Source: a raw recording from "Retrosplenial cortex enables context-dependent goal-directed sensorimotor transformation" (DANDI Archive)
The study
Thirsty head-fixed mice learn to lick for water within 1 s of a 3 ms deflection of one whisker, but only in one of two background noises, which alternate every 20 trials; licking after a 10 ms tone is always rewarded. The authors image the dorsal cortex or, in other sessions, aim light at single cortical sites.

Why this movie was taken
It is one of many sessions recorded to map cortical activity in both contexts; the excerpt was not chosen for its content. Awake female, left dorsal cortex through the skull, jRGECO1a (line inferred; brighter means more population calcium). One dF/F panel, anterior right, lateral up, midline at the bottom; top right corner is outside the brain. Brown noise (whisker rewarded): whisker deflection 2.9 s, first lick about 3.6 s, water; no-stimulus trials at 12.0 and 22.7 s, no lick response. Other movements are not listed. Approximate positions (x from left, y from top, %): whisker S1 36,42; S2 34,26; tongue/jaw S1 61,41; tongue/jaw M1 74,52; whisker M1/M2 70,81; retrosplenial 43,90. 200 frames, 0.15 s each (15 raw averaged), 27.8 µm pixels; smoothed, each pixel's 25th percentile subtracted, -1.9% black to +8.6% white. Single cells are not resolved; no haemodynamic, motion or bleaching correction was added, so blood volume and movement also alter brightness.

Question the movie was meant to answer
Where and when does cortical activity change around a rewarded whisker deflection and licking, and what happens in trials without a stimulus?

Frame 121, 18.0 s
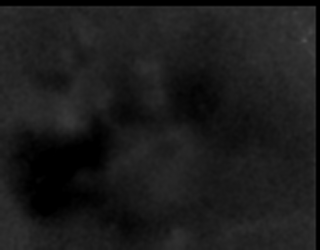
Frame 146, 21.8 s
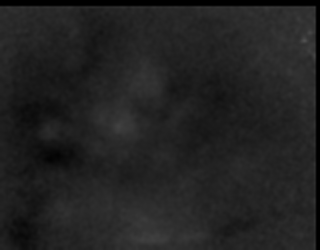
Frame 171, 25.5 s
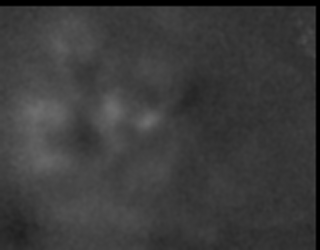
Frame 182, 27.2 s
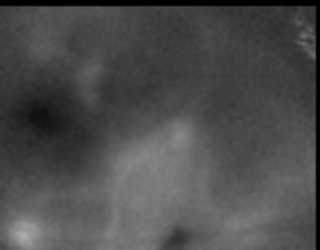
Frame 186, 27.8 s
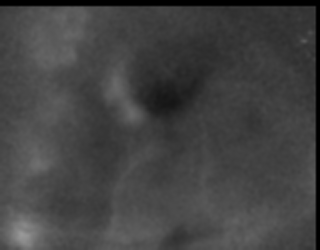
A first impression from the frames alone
Sharp-edged local silences in an awake, task-engaged mouse. Within one or two frames a whole posterior territory drops to the display floor (18.0, 24.9, 29.0 s) and rebounds within a few tenths of a second, while neighbouring cortex stays active. Uncorrected blood volume normally changes over seconds and follows vessels, so this fits populations pausing together. Down-like states are known in quiet wakefulness. Their areal confinement, depth and recurrence during a task are less expected and resemble local off periods. Clipping exaggerates the edges.

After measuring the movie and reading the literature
Brief local blackouts in posterior mouse cortex
In all five calcium movies from four mice doing a licking task, patches at the back of the cortex briefly dimmed, often for only about a seventh of a second, while neighbouring areas stayed brighter; cells pausing together is likely, but was not tested with electrodes.

The tests that would decide this, electrodes in and outside a trough, pupil, and a simultaneous blood channel, could not be run. What follows is seen in brightness; neural silence is inferred.

The first reader noticed that the back of the cortex sometimes goes dark while the rest carries on. That is real. Patches of about 3 to 12 mm2 fall to the display floor at frames 121, 167, 169 and 194, and also at 8 and 158. Between frames 166 and 167 the posterior site goes from 0.0 to at or below -1.9%, partly recovers, falls again at 169 and is +1.8% at 170, while whisker S1 and the auditory site stay above zero. Of 23 large one-frame dips, 22 were posterior; over five calcium movies 100 of 121, against 64 of 110 equally brief bumps.

The sharp edge is largely clipping: visible flanks spread over about half a millimetre. Shapes vary (Dice 0.24-0.75), though frame 167 matches two troughs of another session.

Troughs occur in five of five calcium movies from four mice; the single tdTomato movie shows no such patch, but vessels and skull edge. Its rarest posterior one-frame falls (-2.3%) are nevertheless not far below those of calcium movies, and corner flicker exceeded its median in four of eight trough frames; fine structure did not change. The speed suits the line: Thy1-jRGECO1a GP8.20, half-decay near 150 ms. A 3-4% drop in one frame then needs firing almost to stop, an inference.

Averaging 15 raw frames blurs and lengthens events; percentile subtraction only shifts the level; clipping hardens edges. A few faulty raw frames could mimic a one-frame trough, but not the repeated, partial or multi-frame ones.

What kind of pause? The favoured sites, a posterolateral patch and a medial strip, resemble the V1 and retrosplenial pair in which 5-Hz bouts were imaged by voltage in awake mice, and 3-6 Hz calcium fluctuations reflect local spiking. I favour a familiar low-frequency waking state, without claiming the rhythm: only one or two of about 13 large PB177 episodes are paired at 0.3 s, autocorrelation there is negative, and 3.3 Hz is the Nyquist limit. PB188 holds a trough for about a second and PB185 shows troughs in somatosensory and frontal cortex. A link with licking is not established.

The source passages read do not describe these events. What remains new is modest: area-sized, mostly single calcium troughs in a task. Aperiodic OFF periods are possible but undistinguished here.

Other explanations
1) Aperiodic local OFF/down states (local sleep-like), about 25%. For: most large PB177 episodes are single; PB188 f15-21 lasts about 1 s; neighbours stay bright. Against: most last one frame; spikes, LFP and sleepiness not measured.
2) Sensory or eye-related suppression (blink, saccade, light change), about 7%. For: posterior site resembles V1. Against: medial strip and, in PB185, somatosensory/frontal cortex are hit too. Eye data not in the clip.
3) Fast haemodynamic or movement change, about 7%. For: uncorrected data; corner flicker above median in 4 of 8 troughs; one control only. Against: no vessel pattern, reversal in 150 ms, no fine-structure change, no such patch in tdTomato.
4) Optical, acquisition or averaging fault, about 5%. For: f167 is smooth, oval and one frame long; a few grossly bad raw frames inside a 15-frame mean cannot be excluded without the raw data. Against: irregular shapes elsewhere, partial troughs before and after (f166, f168), multi-frame troughs (PB188 f15-21, PB185 f88-95), similar sites in four mice.
5) Decay after a bright event: contributes to some falls, but not to dips from near baseline (main f166 0.0 to below -1.9; PB188 f163 +1.2 to -2.2).

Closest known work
Nearest opened: PMC12894671 (passages): wide-field voltage imaging in awake mice; spontaneous 5-Hz bouts in V1 (median about 0.5 s); visually evoked bouts co-occur in retrosplenial cortex, with cycles of depolarisation then hyperpolarisation of the V1 pyramidal population. Same: regions, awake, brief. Differs: voltage, untrained mice without a task, rhythm rather than calcium troughs; periodicity is not shown here. Left as new: only the sight of area-sized, mostly single calcium troughs in single trials of a whisker/tone task.
PMC7758730 (passages): wide-field GCaMP in tasks; 3-6 Hz power mostly reflects local spiking (muscimol left 18.7%), falls with engagement, and is predominantly global. Differs: power statistics, not area-confined troughs.
PMC6181368 (passages): indicator kinetics only.
PMC5444194 (visually evoked 3-5 Hz Vm oscillations) and PMC8815448 (Nestvogel and McCormick): tried, not in the open collection; known only from the reference list in a check.
PMC12632314 (abstract only): induced, not spontaneous, ON/OFF periods in awake mice.
PMC4686423 (abstract only): local slow waves evoked by thalamic reticular activation.

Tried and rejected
Sharp borders as areal edges: rejected, largely clipping. Too fast for the indicator: rejected after finding the 150 ms half-decay. Movement: not supported by fine structure, not fully excluded by corner flicker. Blood: tdTomato looks different, but one mouse only. A 3.3 Hz rhythm: not demonstrated, negative autocorrelation at 0.3 s. Fewer dips around licks: not established. PB176 threshold maps: unusable because of large slow global swings. Last search on local sleep was refused, so novelty against that literature is untested.

